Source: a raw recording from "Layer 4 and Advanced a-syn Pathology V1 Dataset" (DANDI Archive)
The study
Alpha-synuclein preformed fibrils, which seed Lewy-like aggregates, were injected into mouse primary visual cortex (V1). Neuronal calcium was then imaged there in vivo, in layer 4 at 3-6 months after injection and, in another mouse line, at a later stage of pathology.

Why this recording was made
It is one of many runs in the collection, a spontaneous activity run in live Scnn1a-Cre:GCaMP8s mouse 1420, 4 months after injection. The file does not say whether this mouse received fibrils or was a control. Two-photon imaging shows GCaMP8s, mainly in layer 4 excitatory neurons; it brightens when they fire and does not label aggregates. Left: fluorescence, fixed contrast. Right: dF/F in the same field, against each pixel's 30th percentile in this clip, 0% (black) to +84% (white); fine speckle is noise and embossed edges are tissue motion. The clip covers 59.6 s in 150 frames, about 0.4 s apart, each averaging 4 raw frames (10 Hz), so fast events are blurred. It is an excerpt (raw frames 838-1437 of 3000), rigidly aligned, smoothed and downsized. Scale not recorded; orientation may be rotated or mirrored.

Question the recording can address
Which cells change in brightness without a stated visual stimulus, when, and how are these changes distributed over the field and in time?

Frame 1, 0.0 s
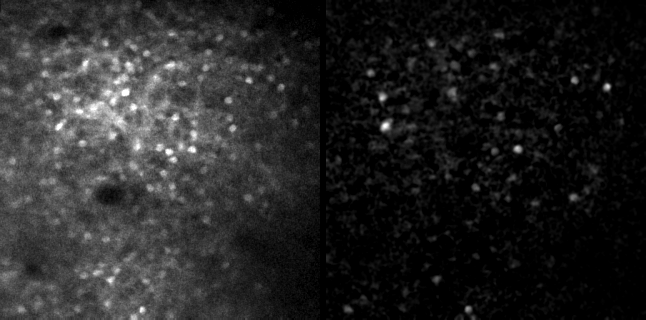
This is layer 4 of mouse V1, where Scnn1a-expressing excitatory neurons, known from other work to receive thalamic input and relay it mainly to layer 2/3, carry the calcium sensor GCaMP8s. When such a neuron spikes, voltage-gated channels admit calcium, the sensor binds it and brightens, and extrusion and buffering then dim it again. Without a stated stimulus, firing here would come from ongoing thalamic drive, recurrent excitation among layer 4 cells and shifts in behavioural state, held in check by inhibitory neurons that are largely unlabelled. The recording asks which cells join this spontaneous activity and whether they do so singly or together; whether this mouse carries fibril-seeded pathology is not stated.

Labelled somata are densest in one patch, embedded in a haze of dendrites and axons, with a smaller group beyond the dark, unlabelled gaps that are probably blood vessels. Resting brightness also reflects sensor expression and focus, so activity is better read from dF/F. There the network is sparsely active: a dozen or so scattered, soma-sized spots stand above baseline, strongest in two nearby cells at the flank of the dense patch, while most neurons and the neuropil stay near baseline. One frame cannot tell whether these transients are rising or decaying.

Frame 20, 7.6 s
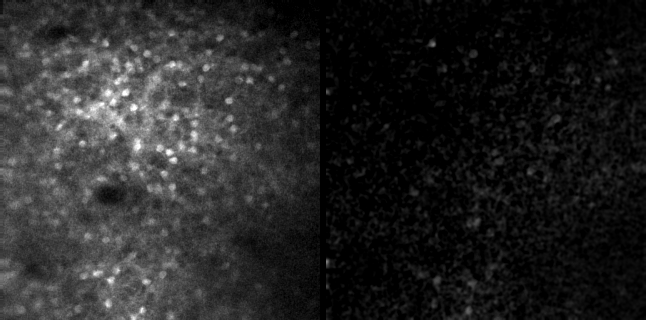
The network falls quieter as the opening transients decay, and too few new ones appear to replace them. The two strongest cells at the flank of the dense patch were already on their way down: both lose most of their dF/F by about 1.6 s, as expected if firing stopped and calcium was extruded faster than it entered. A cell in the middle of the field fades by 2.4 s, while its neighbour brightens separately at 2.0 s and again around 4.4 s, so adjacent neurons do not share one time course.

One neuron at the sparse edge, away from the patch, sags by 2.4 s, brightens again from 3.2 s, is strongest at 5.2 s and is nearly back to baseline at 7.6 s. Such renewed rises point to repeated bouts of spiking rather than one slow decay. Other cells, such as one near the smaller group at 4.0 s, brighten only briefly.

No burst recruits many somata. A diffuse rise of roughly 5% does cover most of the field from 3.2 to 4.8 s, with somata distinct, and a fainter one returns by 7.2 to 7.6 s. Neuropil activity could produce these without local spiking, but a field-wide brightness change cannot be excluded.

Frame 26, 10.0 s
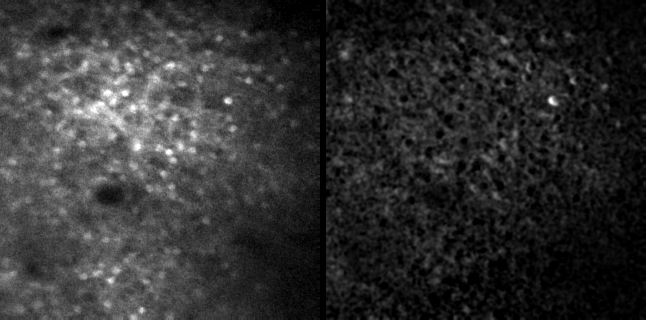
One layer 4 neuron at the sparse flank of the dense patch now fires strongly while the cells around it stay comparatively quiet. Its GCaMP8s signal is faint at 8.8 s, clear at 9.2 s and strongest at 9.6 s. That climb over several averaged frames suggests calcium entering through a burst or repeated spikes faster than it is extruded, rather than one isolated spike. It is still bright at 10.0 s, so its decay has not been seen. A neuron at the lower edge of the patch stays modestly raised from 8.0 to 9.2 s, again on its own time course.

At 10.0 s the haze between cells rises by about 10% across nearly the whole field, while many somata appear as dark holes. The raw image also softens, so some tissue motion or focus shift contributes and explains part of the holes. A focus shift alone should brighten some places and dim others, however, so a rise in so many places also fits added neuropil activity, perhaps with a movement or arousal change. The two cannot be separated here.

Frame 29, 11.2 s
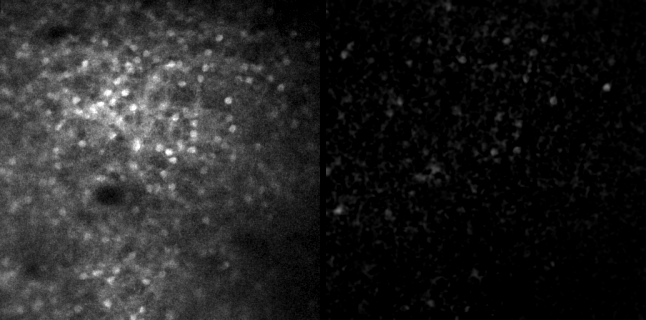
A brief, loosely shared bout of activity passes through layer 4, then subsides. At 10.4 s, neurons at three separate places on the field's margins, one of them at the outer edge of the dense patch, are about equally bright while the flank neuron is still bright, and weaker signals appear in several cells of the patch, including two above the large dark gap. The patch-edge cell had already begun to rise at 10.0 s. Such distant cells probably share an input, from thalamus or a shift in arousal, though chance overlap is possible in a sample this small.

The flank neuron dims from 10.8 s and is faint by 11.2 s, consistent with its firing having slowed or stopped. The marginal cells also fade, while two cells at the lower edge of the patch stay modestly raised.

The haze persists at 10.4 s, still about 11% above baseline across the field although somata are sharp again and few appear as holes, then clears by 11.2 s. Defocus therefore does not readily explain it, and real neuropil activity becomes more plausible, perhaps coinciding with movement. In layer 2/3 of mouse V1, stimulus-independent neuropil fluctuations are highly coherent over at least 200 µm (PMC5519560).

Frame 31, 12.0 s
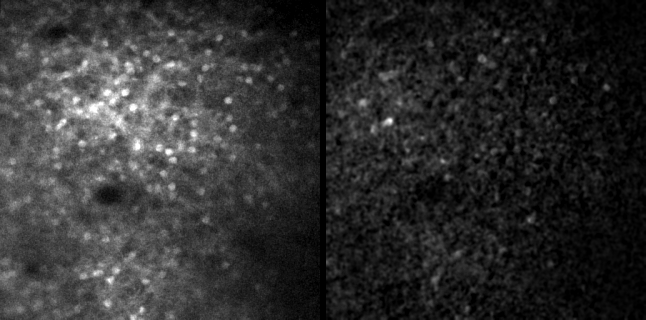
A small local group of layer 4 neurons becomes active at one margin of the dense patch as the earlier bout finishes fading. One soma there goes from no clear signal at 11.2 s to the strongest in the field at 12.0 s, with weaker rises in an adjacent cell and others nearby. So steep an onset fits a fresh burst of spikes admitting calcium. Neighbours rising together could share thalamic input or excite one another, though the data cannot separate these. Activity is not confined to them: a cell across the patch also brightens modestly, while the marginal neuron and the two lower-edge cells fall toward baseline.

The tissue shifts at 11.6 s, leaving embossed edges that obscure which cell rose first and make a small focus change a possible contributor. By 12.0 s those edges are largely gone, yet a faint haze remains, weaker over the large dark gap. Neuropil activity accompanying movement is plausible, but unproven.

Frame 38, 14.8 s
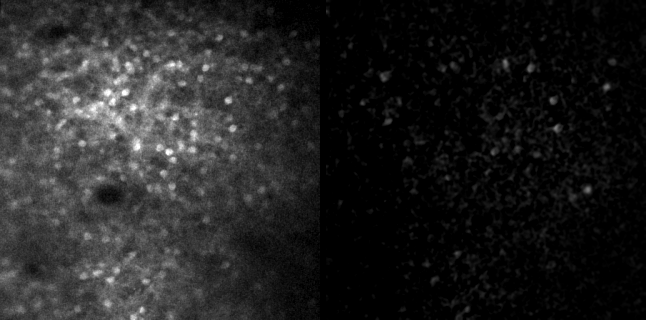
Layer 4 activity passes from the local group at the patch margin to a few scattered neurons, mostly on the sparser side of the field, while the background signal falls. The leading margin cell stays strong at 12.4 s, dims by 12.8 s and is faint by 13.6 s, as expected once its burst ends and calcium is cleared. Its weaker neighbours fade too, so the group did not recruit a lasting local burst. A neuron below it rises at 12.8 s, persists to 14.0 s and is nearly gone by 14.8 s.

Several sparse-side cells become clearer from 13.6 to 14.4 s. One near the outer edge peaks around 14.4 s, while another remains raised at 14.8 s. Their staggered timing argues against one synchronous volley.

Most of the dense side's haze drops to baseline or below by 14.8 s. Reduced neuropil activity could explain this, but tissue moved at 14.0 s, so a changed focal plane may contribute, and may also make some outlying cells look brighter.

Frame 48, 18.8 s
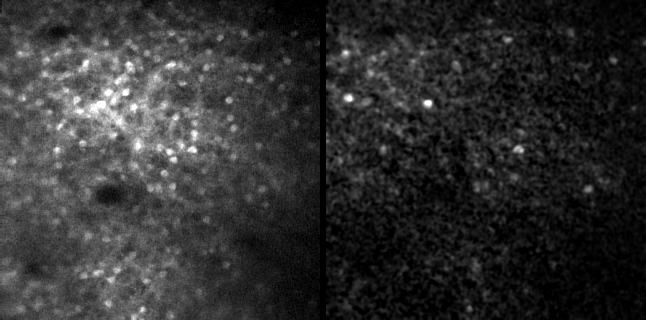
Layer 4 shifts from prolonged firing in two widely separated neurons to new activity within the dense patch. The sparse-side cell still raised at 14.8 s strengthens by 15.6 s, then declines to a faint signal at 18.0 s, with a modest rise again at 18.8 s. At the patch's outer margin, another neuron goes from little signal at 15.6 s to very bright at 16.0 s. It stays bright through 17.6 s before fading by 18.8 s, so repeated spikes probably kept admitting calcium after the abrupt onset.

As that cell fades, two others, one at the margin and one deeper in the patch, are faint at 18.0 s and strong at 18.8 s. Their similar timing permits shared thalamic or recurrent excitation, or chance. Haze rises around them while somata remain fairly sharp, which favours some local neuropil activity, though a small focus change could contribute.

An earlier diffuse rise, at 15.2 to 15.6 s, is confined to the sparse side and part of the smaller group, about 5 to 15% above baseline at first while the opposite side of the field stays slightly below it. With somata sharp and the rise this local, regional neuropil activity is the likelier reading.

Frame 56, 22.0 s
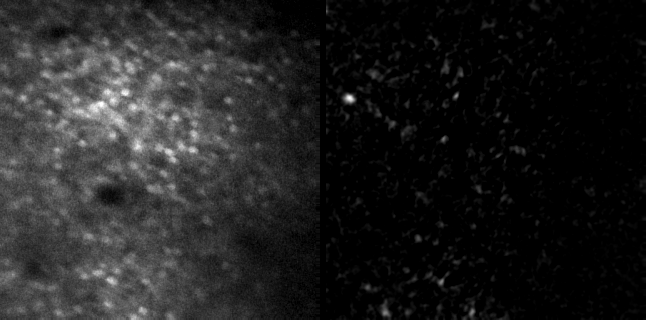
Layer 4 narrows to a few persistently active neurons, and by 22.0 s only one stays clearly bright. The margin cell and the deeper patch cell that lit up by 18.8 s both remain strong through 20.8 s. This is longer than one short burst would explain, so repeated spikes probably kept admitting calcium. A third neuron, at the lower flank of the patch, strengthens at 19.2 s, weakens by 20.4 s and partly recovers at 20.8 s, while a cell between the first two becomes clear only at 20.8 s. Their differing courses favour individual firing over one shared volley.

Haze peaks around 19.2 s, when somata are sharp, and recedes by 20.8 s, consistent with falling neuropil activity. It rises again across the field at 21.2 s, just before the tissue moves strongly and smears cells at 21.6 s, so this second rise could be neuropil activity accompanying a movement or an effect of the movement itself. At 22.0 s the image is still soft and dimmer. The margin cell is probably still active, but the other cells' disappearance and the background drop may reflect focus loss rather than silence; the deeper cell was still fairly bright at 21.2 s.

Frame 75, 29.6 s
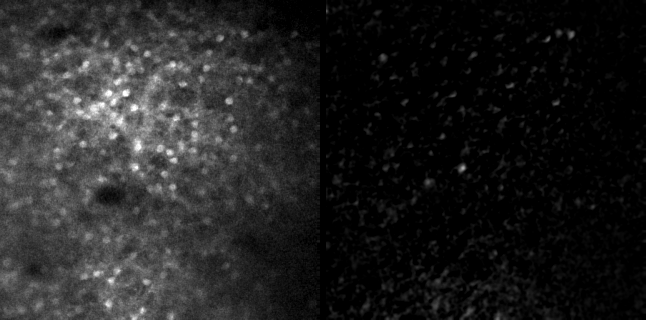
Layer 4 goes through another diffuse rise and then its quietest stretch so far, with few neurons carrying strong transients. The margin cell is still bright at 23.2 s and faint by 24.4 s, as expected once sustained firing ends. In that sharper view no other strong cell reappears in the patch, so the deeper cell lost at 22.0 s had probably stopped firing, not just left focus. A neuron beside the large dark gap is newly bright at 23.2 s, dimmer at 24.4 s and gone by 25.6 s, a course that fits one short burst.

Haze covers most of the field at 23.2 s while somata stay distinct, then recedes from the patch first; neuropil activity is plausible, though refocusing could add to it. By 27.2 to 28.4 s almost nothing exceeds baseline, but the tissue is blurred, so weak transients may be missed. Somata sharpen at 29.6 s and the patch's haze stays low, which favours a real lull. A lower-flank cell and a few at the upper margin are modestly raised, with faint haze over the smaller group.

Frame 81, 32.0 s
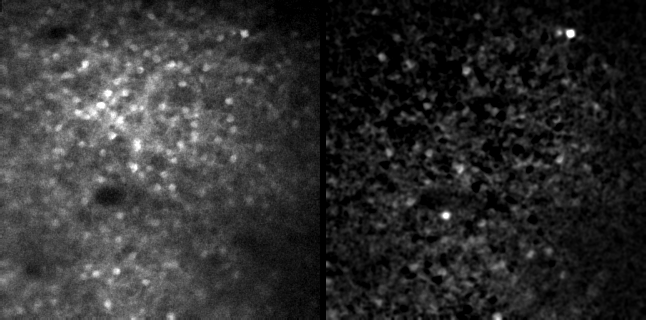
Layer 4 comes out of a real lull with a few cells firing on top of a wider, ambiguous rise. At 30.0 and 30.4 s almost no neuron exceeds baseline although somata are sharp, so focus loss does not readily explain the silence; the background is also below baseline across the field. A neuron at the rim of the large dark gap then brightens at 30.8 s, dims at 31.2 s and is lost by 31.6 s, consistent with a brief burst, though a small shift of the gap's edge could add to it.

Two widely separated neurons, one just beyond that gap and one at the upper margin, become visible together at 31.6 s and much brighter at 32.0 s. Their spikes are probably still admitting calcium faster than it is cleared. A common thalamic or arousal-related input could time both, but two cells could also coincide by chance. The margin neuron, with its weaker neighbour, was among those modestly raised at 29.6 s.

Haze rises at 30.8 s, drops at 31.2 s and returns. At 32.0 s many soma-sized spots appear beside dark holes although the image keeps its sharpness. The focal plane has probably shifted enough to trade some somata for others, so most of these weak spots need not be firing cells.

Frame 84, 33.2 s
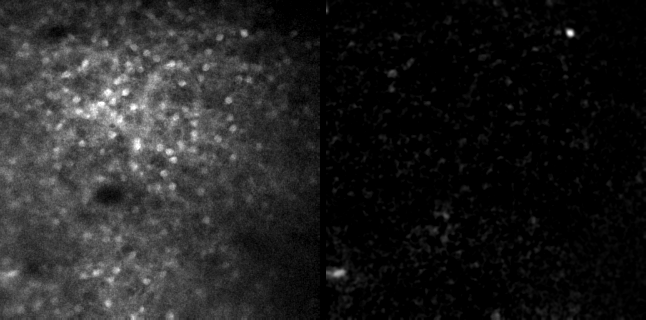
Layer 4 settles back into sparse activity, and the two neurons that brightened together at 32.0 s now part ways. The cell beyond the large dark gap loses most of its signal by 32.4 s and is barely detectable at 33.2 s, as expected after a short burst, though refocusing may exaggerate the first drop. The upper-margin neuron stays bright throughout, so it probably kept spiking, while its weaker neighbour fades. Any shared input may have timed their onset but did not set how long each fired.

At the field's edge, beyond the smaller group, a new signal is faint and diffuse at 32.8 s and bright by 33.2 s, also in raw fluorescence. Its elongated shape could be a dendrite, a soma with a process or two adjoining cells.

Haze falls sharply at 32.4 s as the soma-shaped holes vanish, which supports motion or defocus at 32.0 s. Its further decline while somata stay distinct suggests that neuropil activity also subsides.

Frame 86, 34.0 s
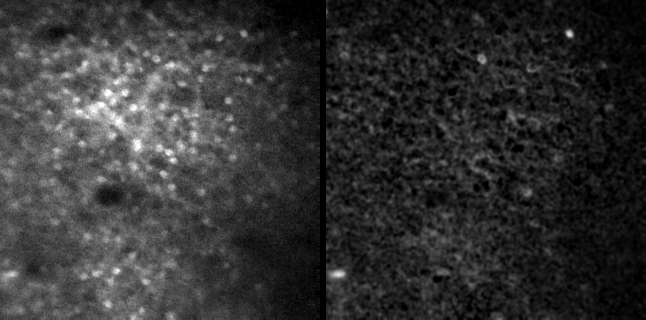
Layer 4 holds its sparse state through 33.6 s, with firing confined mainly to two distant sites, before a field-wide change at 34.0 s whose cause is mixed. The upper-margin neuron is still bright about 2 s after it lit up but has lost roughly a third of its peak signal, so repeated spikes probably still replace some of the calcium it extrudes while its firing tapers. The elongated structure beyond the smaller group stays bright, which fits continued firing or a slowly clearing burst. Their overlap does not show that they are coupled.

Haze then rises by about 12% almost everywhere within one frame, while many somata turn into dark holes. The tissue shifts slightly, but somata keep most of their contrast, and a focus change should brighten some places and dim others rather than lift nearly all of them. The holes can therefore be somata that did not brighten with the neuropil around them, with displacement sharpening their edges; a field-wide change in brightness remains possible. Two soma-sized signals emerge with it, one at the top of the dense patch and one at its lower flank. They could be newly firing neurons, or cells brought into focus.

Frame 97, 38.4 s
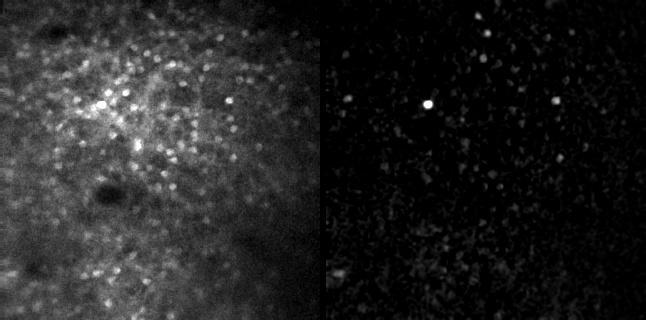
Layer 4 enters a more widely distributed bout of activity, led by one neuron inside the dense patch. That cell goes from no clear signal at 34.0 s to the strongest in the field within one frame and stays very bright through 38.4 s, so repeated spiking probably keeps replacing extruded calcium. It sits where the deeper patch cell fired from 18.8 to 21.2 s. The upper-margin neuron fades, while the elongated structure dims by 35.6 s but partly recovers near 38.0 s, so it was not finished.

Scattered cells join: three near the upper edge, one at the patch's far side and two at the sparse flank. The far-side cell sits where the margin cell fired alongside the leading cell in that earlier episode, so the pair is active together again. Several cells are visible at 34.8 s, weaken at 35.6 s and are clearest together around 36.8 to 37.6 s. Shared thalamic or arousal-related input could time them, but tissue displacement may exaggerate their joint dip and return.

The haze reaches its highest level so far at 34.4 s, about 17% above baseline with somata sharp, and stays raised through 37.6 s, which favours neuropil activity accompanying this bout. By 38.4 s it collapses while most of these cells remain visible, supporting real somatic firing rather than background.

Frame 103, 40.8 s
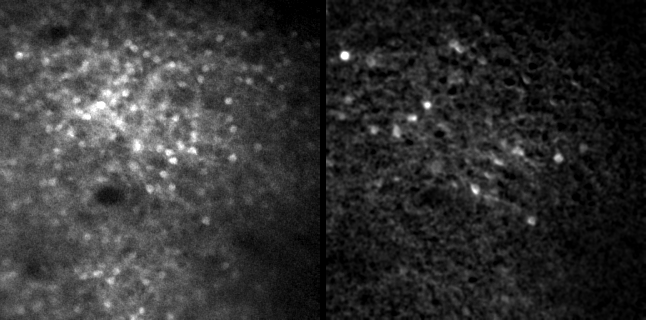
Layer 4 falls back to one dominant neuron, then abruptly recruits a scattered set of cells at 40.8 s. Through 40.4 s the leading cell inside the dense patch stays bright while its signal slowly shrinks, so its firing is probably tapering rather than stopping at once. The upper-edge, far-side and sparse-flank cells fade to faint signals by about 39.2 to 39.6 s, and the haze flickers weakly without somatic recruitment, so the wider bout has ended.

Within one frame, a neuron at the patch's outer margin goes from faint to the brightest in the field, also in raw fluorescence, which fits a strong burst admitting calcium. Others brighten near the leading cell, along the lower flank and on the sparse side. Shared thalamic or arousal-related input could time them. However, haze, dark soma-shaped holes and stretched outlines appear simultaneously, so tissue displacement probably creates or exaggerates some of the weaker signals; whether they persist once the tissue settles will help separate the two.

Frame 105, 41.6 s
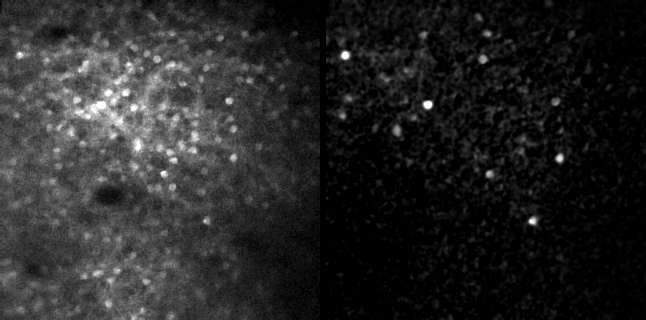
Layer 4 keeps a core of scattered, truly active neurons as the tissue settles, which answers part of the question left at 40.8 s. The outer-margin cell and one on the sparse flank stay bright after the soma-shaped holes and stretched outlines disappear, so their signals were probably calcium from spiking rather than displacement. The cell inside the dense patch that led the previous bout brightens again beside them; its calcium has now stayed high for about 7 s, since 34.4 s. An isolated neuron beyond the patch's lower edge strengthens sharply at 41.2 s and remains bright at 41.6 s, consistent with a fresh burst.

The stretched lower-flank signal vanishes within one frame, so it was probably largely a motion effect. A round soma nearby emerges at 41.2 s and is clearer at 41.6 s, as do weaker cells near the upper edge; refocusing could contribute to these. The smaller group stays quiet. Shared input may have timed part of this distributed bout, but the cells strengthen at different moments. Haze collapses while somata sharpen slightly, so settling tissue may account for part of its loss and subsiding neuropil activity for the rest.

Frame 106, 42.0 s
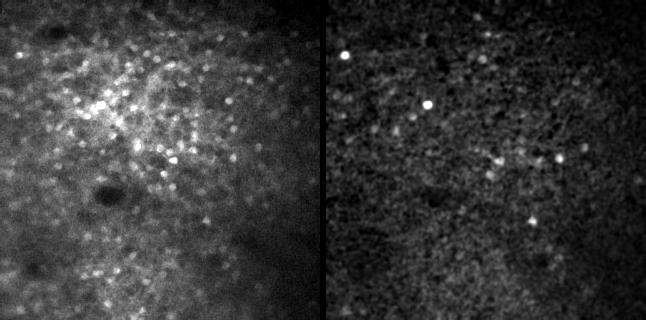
Layer 4's core of active neurons keeps firing while the background around it rises again. The outer-margin cell is still very bright and the sparse-flank cell remains clear, so their calcium has stayed high since 40.8 s; the deep patch cell has done so far longer, since 34.4 s. Repeated spikes are the likeliest explanation for all three. The isolated neuron below the patch is dimmer, as if its burst is past its peak. Several upper-edge cells fade, while a neuron beside the round lower-flank soma goes from no clear signal to bright, also in raw fluorescence, and a weaker one appears farther out on the sparse side. The active set is therefore turning over cell by cell.

Haze returns within one frame, by about 15% nearly everywhere, including over the smaller group. The large dark gap gains a similar fraction of its own faint light, which is probably out-of-focus fluorescence from the surrounding tissue. Somata remain distinct and the tissue hardly moves, so a broad rise in neuropil activity is more plausible than displacement, though a field-wide brightness change cannot be ruled out. Small dark spots near some cells show that slight displacement still affects the weakest signals.

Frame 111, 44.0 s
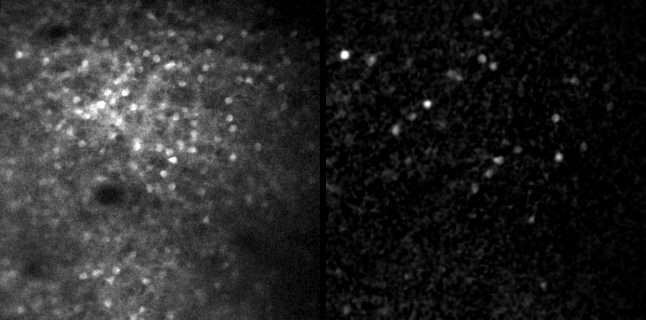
Layer 4's bout broadens to more neurons near 43.2 s and then begins to subside, while a few cells keep firing. The outer-margin neuron remains very bright at 44.0 s, more than 3 s after its onset, so repeated spikes probably still replace the calcium it extrudes; the deep patch and sparse-flank cells have started to weaken. The isolated neuron fades gradually, as expected after its burst.

The lower-flank pair takes separate courses: the round soma is strongest around 42.4 to 42.8 s, its neighbour at 43.2 s. Both remain visible after the displacement artefacts clear, which supports real firing. Another sparse-side neuron becomes clear at 43.2 s and persists, as does a weaker one beside the outer-margin cell, whereas the smaller group brightens only briefly.

Haze rises at 43.2 s with somata distinct, then collapses by 44.0 s. Falling neuropil activity is plausible, though refocusing may contribute, and losing that background could exaggerate the shared dimming of somata.

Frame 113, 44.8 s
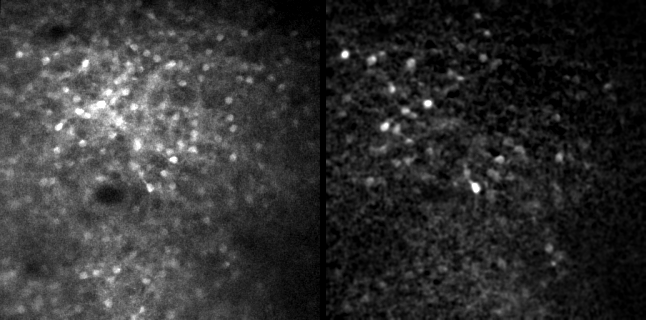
Layer 4 activity shifts from the sparse side back into the dense patch, where a fresh group of neurons is recruited as the previous bout dies away. The sparse-flank neurons fade by 44.4 to 44.8 s, consistent with slowed firing and calcium clearance, whereas the outer-margin and deep patch cells stay bright and are probably still spiking.

At the patch's lower edge, beside the large dark gap, a neuron climbs from faint at 44.0 s to very bright at 44.8 s, also in raw fluorescence. This rise over successive frames fits accumulating spikes. A thin extension toward the patch could be its proximal dendrite filling with calcium, or signal from an adjoining cell.

Five or more cells in the part of the patch toward the outer margin, away from that neuron, brighten together only at 44.8 s, suggesting shared thalamic or recurrent drive. One of them sits where the strongest flank cell fired at the start of the clip. Haze returns with them while somata stay distinct, so neuropil activity is plausible, but dark edges beside some cells show that displacement may exaggerate the weaker signals.

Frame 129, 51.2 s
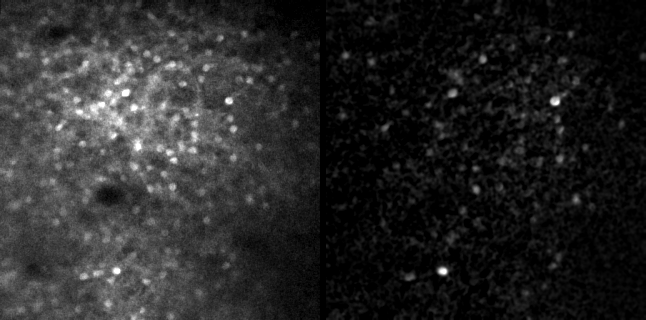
Layer 4 activity first stays in the dense patch, then widens to include the smaller group beyond the large dark gap. At 46.0 s the neuron beside that gap has dimmed to little more than half its peak, but a flank cell is still bright, another near the outer margin is at its strongest, and an upper-edge neuron becomes bright and stays so through 49.2 s, while haze covers the patch. The dimness at 46.8 s coincides with blur, so it need not mean silence.

From 48.0 to 50.0 s activity is among the most widespread in the clip. One neuron in the smaller group goes from no clear signal at 46.8 s to among the field's brightest at 48.0 s, also in raw fluorescence, and is still bright at 51.2 s, probably through repeated spiking. Several patch cells remain active, and two gap-side cells and the outer-margin neuron are bright by 49.2 s, then fade. Haze around the smaller group and toward the gap rises by 20 to nearly 40% at 48.0 s, against 5 to 15% across most of the rest, so local neuropil activity, perhaps from shared input, is likely, though tissue motion is also evident.

By 51.2 s activity is sparse again. The deep patch cell has faded after about 16 s of raised calcium, and the flank neuron that fired at 9.6 s brightens again on the sparse side.

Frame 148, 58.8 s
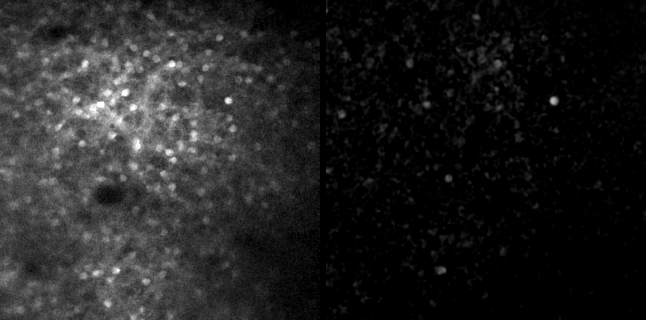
Layer 4 returns to sparse activity, carried mainly by one persistent neuron. The sparse-side cell that was newly bright at 51.2 s strengthens at once and stays very bright through 57.6 s, then weakens by 58.8 s. More than 6 s of high calcium probably requires repeated spiking, now slowing. The leading neuron of the smaller group instead declines over about 2 s, from still bright at 51.6 s to less than half by 53.6 s, and keeps a faint signal until about 56 s, as if its firing tapered while calcium was cleared.

Other neurons join briefly and separately. One well beyond the large dark gap is bright at 53.6 s and fades through 56.4 s, another beside the gap is clearest around 55.2 to 55.6 s, and one at the patch's lower flank is bright at 56.0 s. This staggering favours individual firing over a shared volley.

Haze begins around the smaller group at 52.4 s and spreads by 53.6 s with somata distinct, so neuropil activity is plausible. A pair of signals in the patch appears at 57.2 s, when somata are sharp, and outlasts the blur at 57.6 s only faintly, so it was probably a brief real transient. At 58.0 to 58.4 s the background drops to its lowest of the clip with somata sharp and only the sparse-side neuron clearly active, a lull that begins to lift by 58.8 s.

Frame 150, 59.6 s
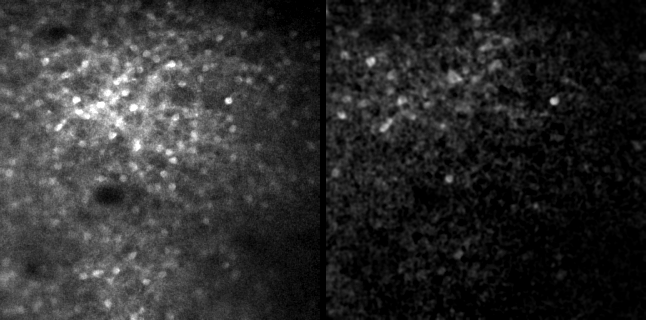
Layer 4 begins another distributed bout, mostly in the dense patch and along its outer side, just as the clip ends. A neuron near the patch's outer margin emerges at 59.2 s and is clearly bright at 59.6 s, also in raw fluorescence, consistent with spikes still adding calcium. Several others strengthen by then, including an elongated signal that is probably two adjoining neurons: its two ends fired separately before, one at 0.0 and 44.8 s and the other at 12.0 s. An upper-patch neuron instead reaches its level at 59.2 s and rises no further, so the cells are not in lockstep even if shared thalamic or recurrent drive times the bout.

The persistent sparse-side neuron keeps about half its peak signal, while the smaller group's lead cell fades out. Haze rises 10 to 20% over the patch but hardly at all beyond the gap, with somata sharp and little movement, so regional neuropil activity is likely. Over the minute, activity was sparse at first, much denser between about 34 and 51 s and sparse again afterwards, with individual cells firing for differing durations within loose, intermittent bouts. This cannot be attributed to pathology without knowing the mouse's treatment.

